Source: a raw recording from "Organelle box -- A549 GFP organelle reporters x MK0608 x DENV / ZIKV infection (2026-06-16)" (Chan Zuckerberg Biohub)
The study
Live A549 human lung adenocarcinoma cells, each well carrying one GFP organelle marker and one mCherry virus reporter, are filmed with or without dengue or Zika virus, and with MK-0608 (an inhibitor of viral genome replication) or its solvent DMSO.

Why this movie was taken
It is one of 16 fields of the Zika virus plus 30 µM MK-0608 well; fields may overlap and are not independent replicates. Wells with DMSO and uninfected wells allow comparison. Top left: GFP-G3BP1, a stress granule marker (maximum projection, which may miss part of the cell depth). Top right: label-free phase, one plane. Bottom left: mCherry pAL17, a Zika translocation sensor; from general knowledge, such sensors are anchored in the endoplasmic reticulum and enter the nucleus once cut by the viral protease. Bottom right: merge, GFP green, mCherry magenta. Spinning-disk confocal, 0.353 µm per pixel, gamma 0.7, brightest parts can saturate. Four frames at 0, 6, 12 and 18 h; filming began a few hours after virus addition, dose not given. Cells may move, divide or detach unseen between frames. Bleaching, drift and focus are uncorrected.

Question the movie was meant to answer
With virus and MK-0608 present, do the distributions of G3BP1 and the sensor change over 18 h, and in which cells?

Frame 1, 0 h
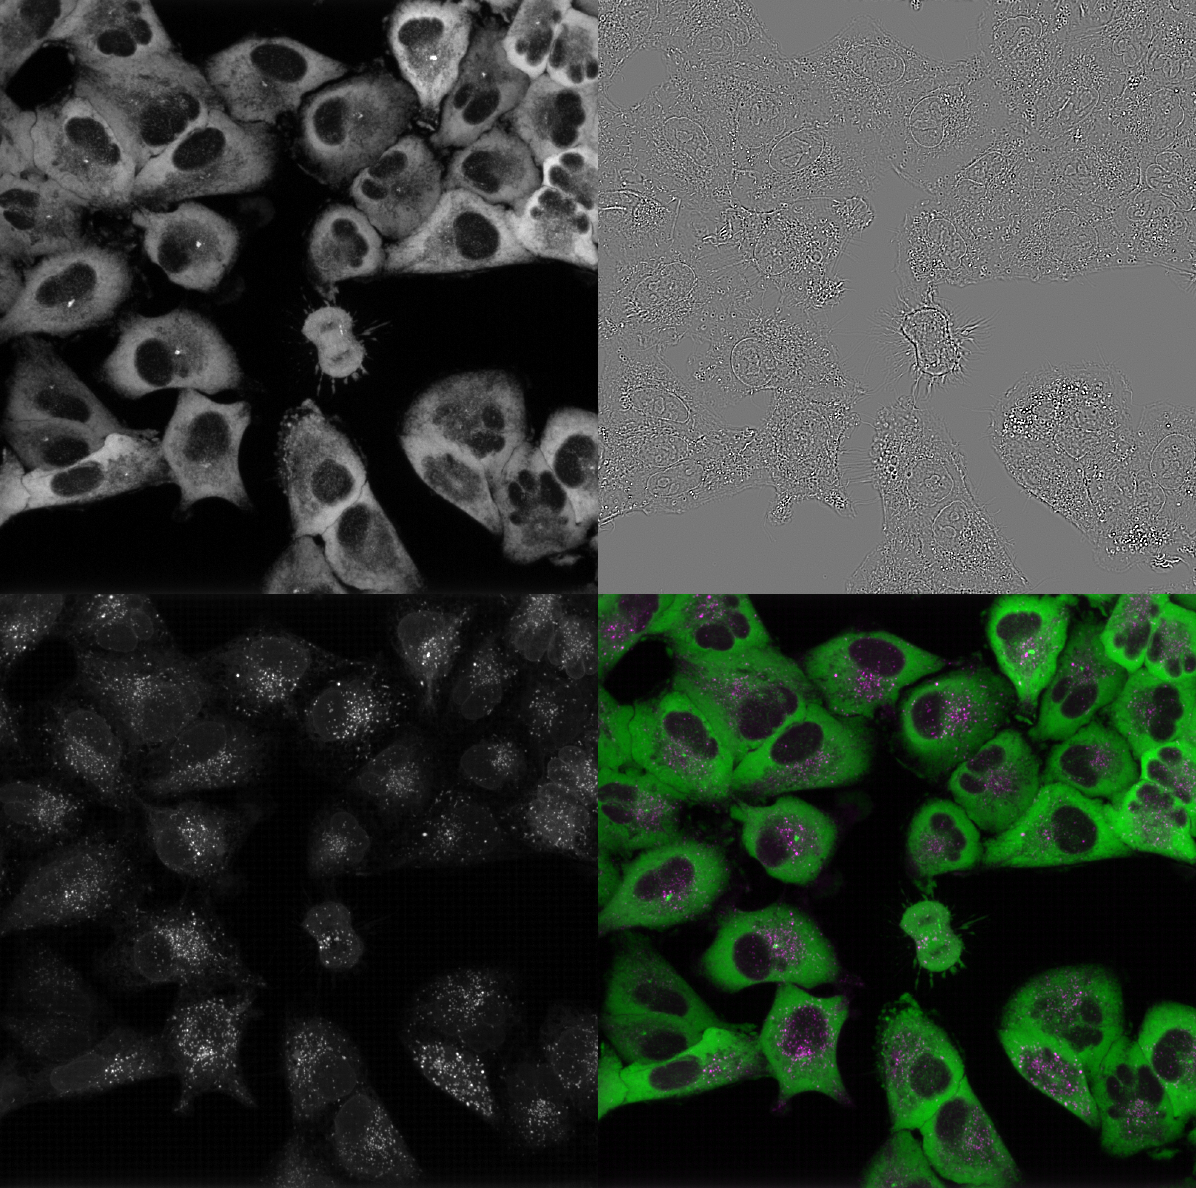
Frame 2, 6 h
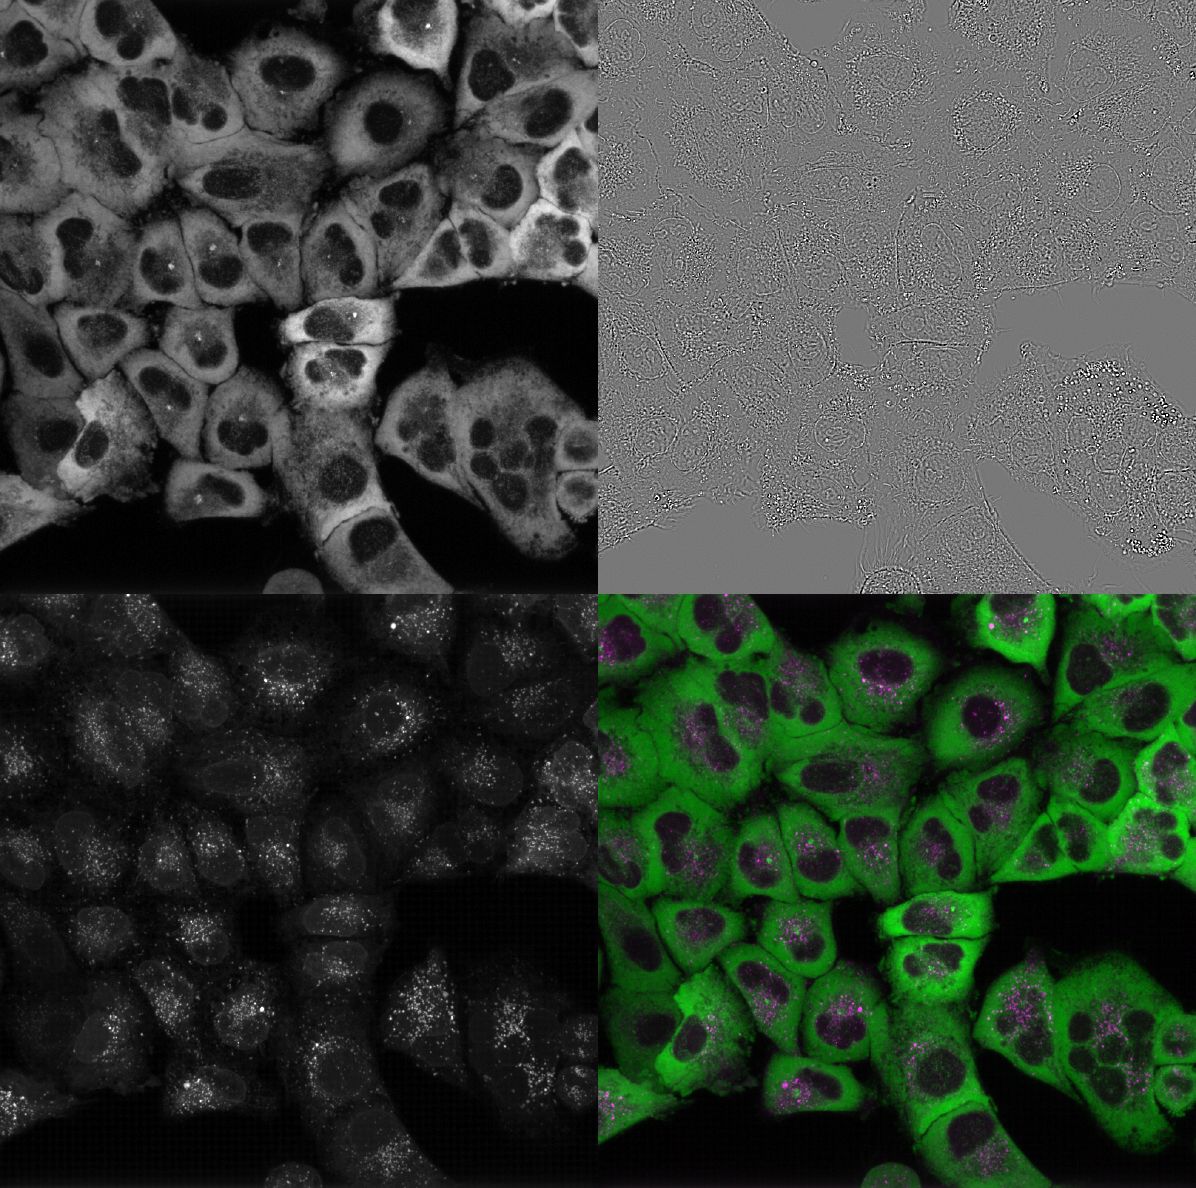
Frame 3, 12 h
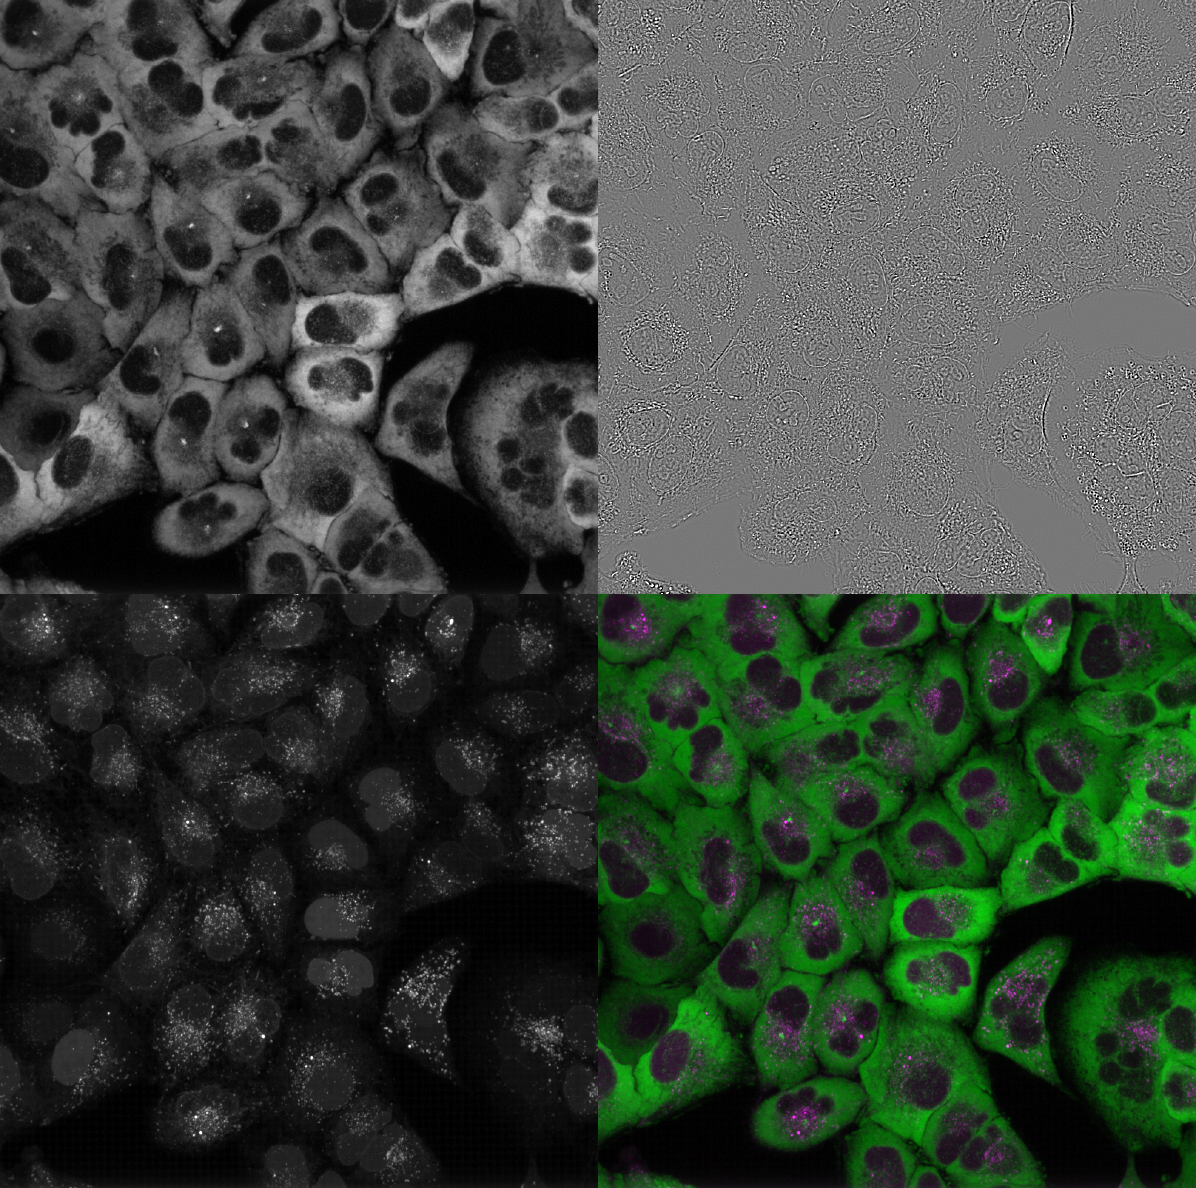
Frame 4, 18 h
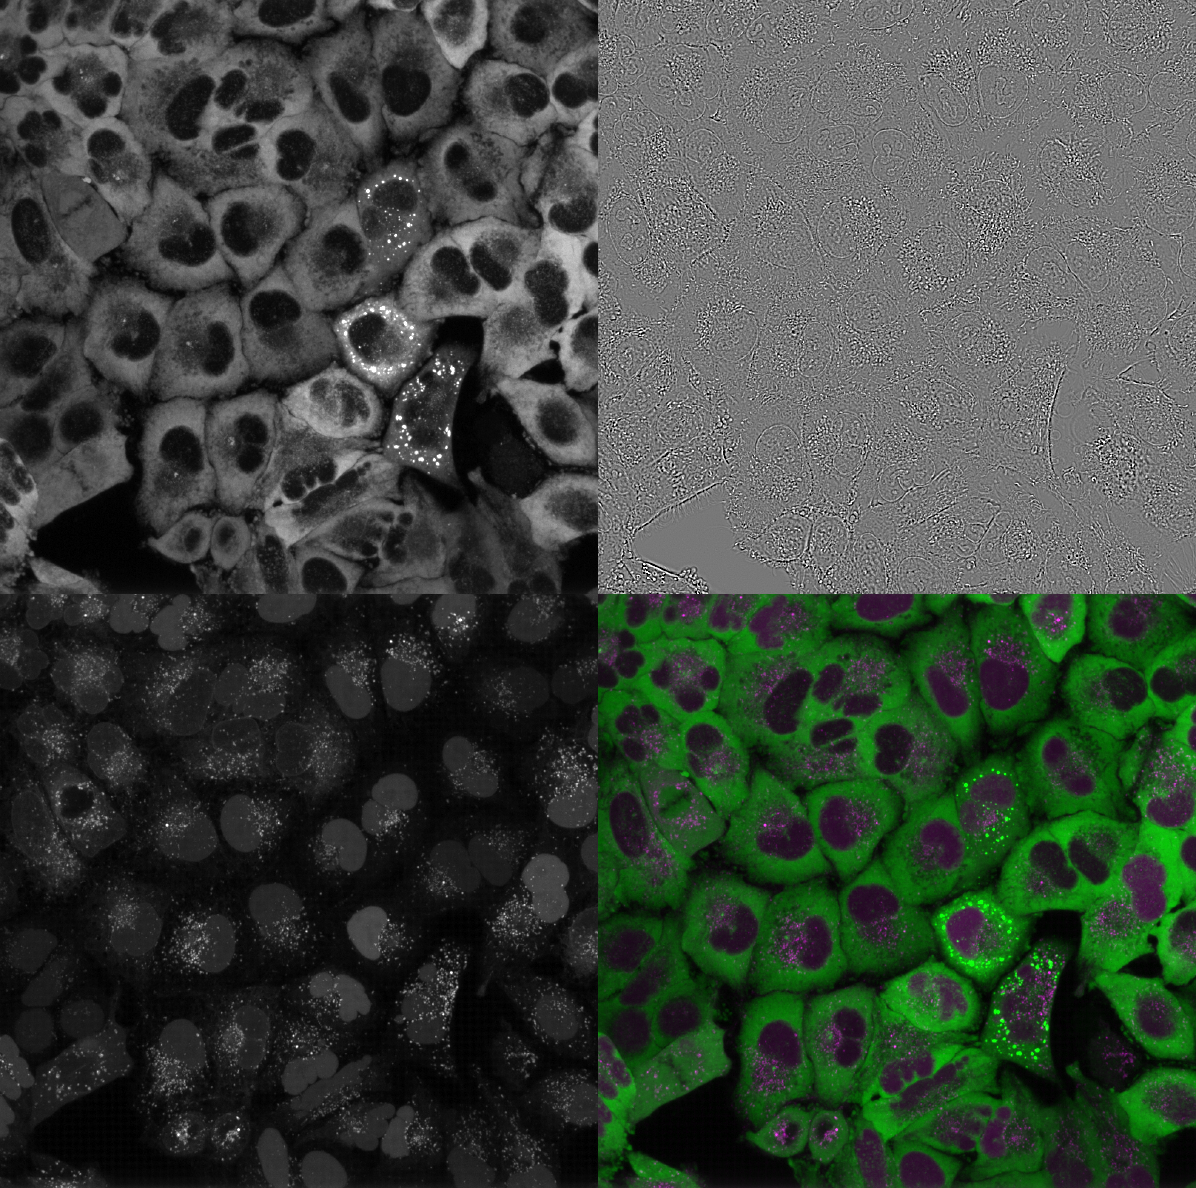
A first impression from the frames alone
Stress granules occur in one cluster of cells, and granule load seems to fall with distance from a possibly dying cell. Seen: the only cells with many G3BP1 granules at 18 h are close neighbours. The wedge cell, next to the G3BP1-poor body, has large granules and a dimmed cytoplasm. The upper daughter is densely granular, and the farther neighbour has fewer, smaller foci. The cells do not all appear to be sisters, so lineage alone does not explain the cluster. Inference: a local trigger may add to cell-autonomous infection, such as virus, viral RNA or danger signals from a dying neighbour, or one shared infection focus. Against a simple gradient, the probable lower sister lies next to both granular cells and has no granules. With three cells, chance clustering is possible.

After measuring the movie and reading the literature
No clear stress-granule gradient around a dying cell
Three nearby cells in one Zika-exposed, drug-treated field formed stress granules by 18 hours, but the two cells closest to the ghost-like body had none, and two of the three already showed an infection-like sensor signal at 12 hours, so a signal spreading from a dying cell is not supported.

Zika-exposed A549 cells treated with MK-0608 were filmed with a G3BP1 marker and a sensor expected to enter the nucleus when the viral protease cuts it. The first reader saw granule-rich cells close together at 18 h near a G3BP1-poor body, and proposed a trigger spreading from a dying cell.

The gradient came out against this. Neither of the two cells centred closest to the ghost has granules, and the lower sister, as far away as her granular sister, has none comparable. Among the three positive cells integrated dot signal does fall with distance, but dot area does not follow it, and an order of three has a one in six chance.

The three cells are real: 3 of 47, with 26, 22 and 17 dots against three or fewer elsewhere, and none granule-rich at 12 h. The dark body is probably a lysed cell, from residual GFP and blebs in phase. That it was the giant cell standing there at 12 h is inferred.

At 12 h two of the three granular cells were first and fourth of 44 positions for nuclear sensor, while the giant cell looked intact and ranked low. This suggests that infection-like signal preceded visible death in those two. Three results weaken it. The wedge ranked 42. An earlier, puncta-contaminated measure placed the upper daughter only 11th. In D6_6, by eye, granule-rich cells lack a clear nuclear sensor. Sensor-bright cells without granules also exist here. The sensor thus neither guarantees nor clearly precedes granules in general.

The clustering is weak: P of 0.04 to 0.055, chosen after looking. It repeats in none of two other MK-0608 fields, one of them with only two cells. Granule-rich cells occur in five of five Zika fields and none of one uninfected DMSO field, so I link granules to infection, at about 60%, with patch or chance grouping unresolved. The uninfected drug wells were not opened. Cause and mechanism are untested.

Maximum projection could hide granules or overlay dots from overlapping cells, and gamma and saturation distort brightness, so granule loads and two-dimensional distances are approximate. They are unlikely to create three whole granular cells. The 6 h sampling could hide brief granules and earlier deaths. A selected field could by itself produce an apparent cluster.

The nearest opened paper reports paracrine G3BP1 foci beside calicivirus-infected cells (PMC8976915). Granules in a minority of Zika-infected cells are also published (PMC6613768). What remains is one ambiguous cell, the wedge. Faster filming of all 16 fields with a dsRNA stain would decide it.

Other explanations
1. Chance grouping without any infection patch (about half of the 60% above). For: P of 0.04-0.055 is post hoc, and clustering is absent in 2 of 2 other MK-0608 fields. Against: 4 of the 5 highest 12 h sensor cells adjoin each other; weak evidence, top 5 P = 0.042 but top 4 P = 0.17.

2. Paracrine granules in bystanders of infected cells, about 15%, mainly for the wedge. For: the wedge, and granule cells in D6_6, lack clear nuclear sensor. Known for a calicivirus (PMC8976915). Against: 2 of 3 granular cells here are sensor-positive.

3. Signal or virus from a dying cell, about 8%. For: the ghost lies beside the wedge; integrated dot signal of the three falls with distance. Against: 0 of 2 nearest cells have granules, the giant cell shows little sensor, and in D6_9 I saw no ghost beside granule cells. Onset order within 12-18 h is unknown.

4. Other stress (drug, crowding, gap edge, light), about 12%. For: uninfected drug wells were not opened. Against: 0 of 1 uninfected DMSO field, which has gaps, and many granules in both drug-free Zika fields.

5. Imaging artefact, about 2%. Projection cannot easily make large dots in whole cells only, but see the full report. About 3% is left for other causes.

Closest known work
NEAREST, PMC8976915 (passages opened): uninfected cells near calicivirus-infected cells form G3BP1 foci, and virus-free supernatant induces them. Same: a neighbour effect on G3BP1 foci. Differs: other virus and cells, signal from infected cells rather than a dead body; here 2 of 3 granular cells are sensor-positive. Left as new: only a possible Zika or dying-cell version of this, which these data do not establish.

PMC6613768 (passages opened): about 10% of Zika-infected Huh7 cells contain TIA-1 granules (1-25% across markers). Same: granules in a minority of infected cells. Differs: fixed cells, no inhibitor, no spatial analysis in the passages read.

PMC5225315 (passages opened): SG-like foci in Zika-infected Huh7 cells alongside suppression of induced granules. Fixed cells; no spatial analysis in the passages read.

PMC13497286 (passages opened): live G3BP1-GFP imaging during SFV and MHV infection; different viruses, no neighbour mapping in the passages read.

PMC9640912 (abstract only): live dengue reporter that depends on protease cleavage.

PMC10830107 and PMC11236161 (abstracts only): G3BP1-dependent condensation of Zika RNA, and Zika NS2B limiting granules.

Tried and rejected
Counting all bright dots per field: rejected, because centrosome-like spots and edges give about 150-300 dots even at 0 h or in the uninfected field; replaced by dots per cell. The automatic dot-cluster finder gave false groups (7 dots in A6_3 at 18 h, where no granular cell is visible; a bright edge fragment can also pass) and merged the wedge with the upper daughter, so its counts are not used as cell counts. The first sensor measure (median of an opened image) was contaminated by perinuclear puncta and gave a less favourable ranking, reported above; it was replaced by a 25th percentile inside the GFP-dark nucleus minus a perinuclear ring. That choice was made after seeing the first result. Fixed circles for granule load overlap neighbours: the lower sister scores 9-15 dots at thresholds 0.08-0.15 but 2 at 0.2 and 0 at 0.3; her nearest-nucleus count is 1. Hand-marked nuclei may miss edge cells. Random-field P values assume 50 cells at least 50 px apart. Sensor state of granule cells in D6_6 was judged by eye only.

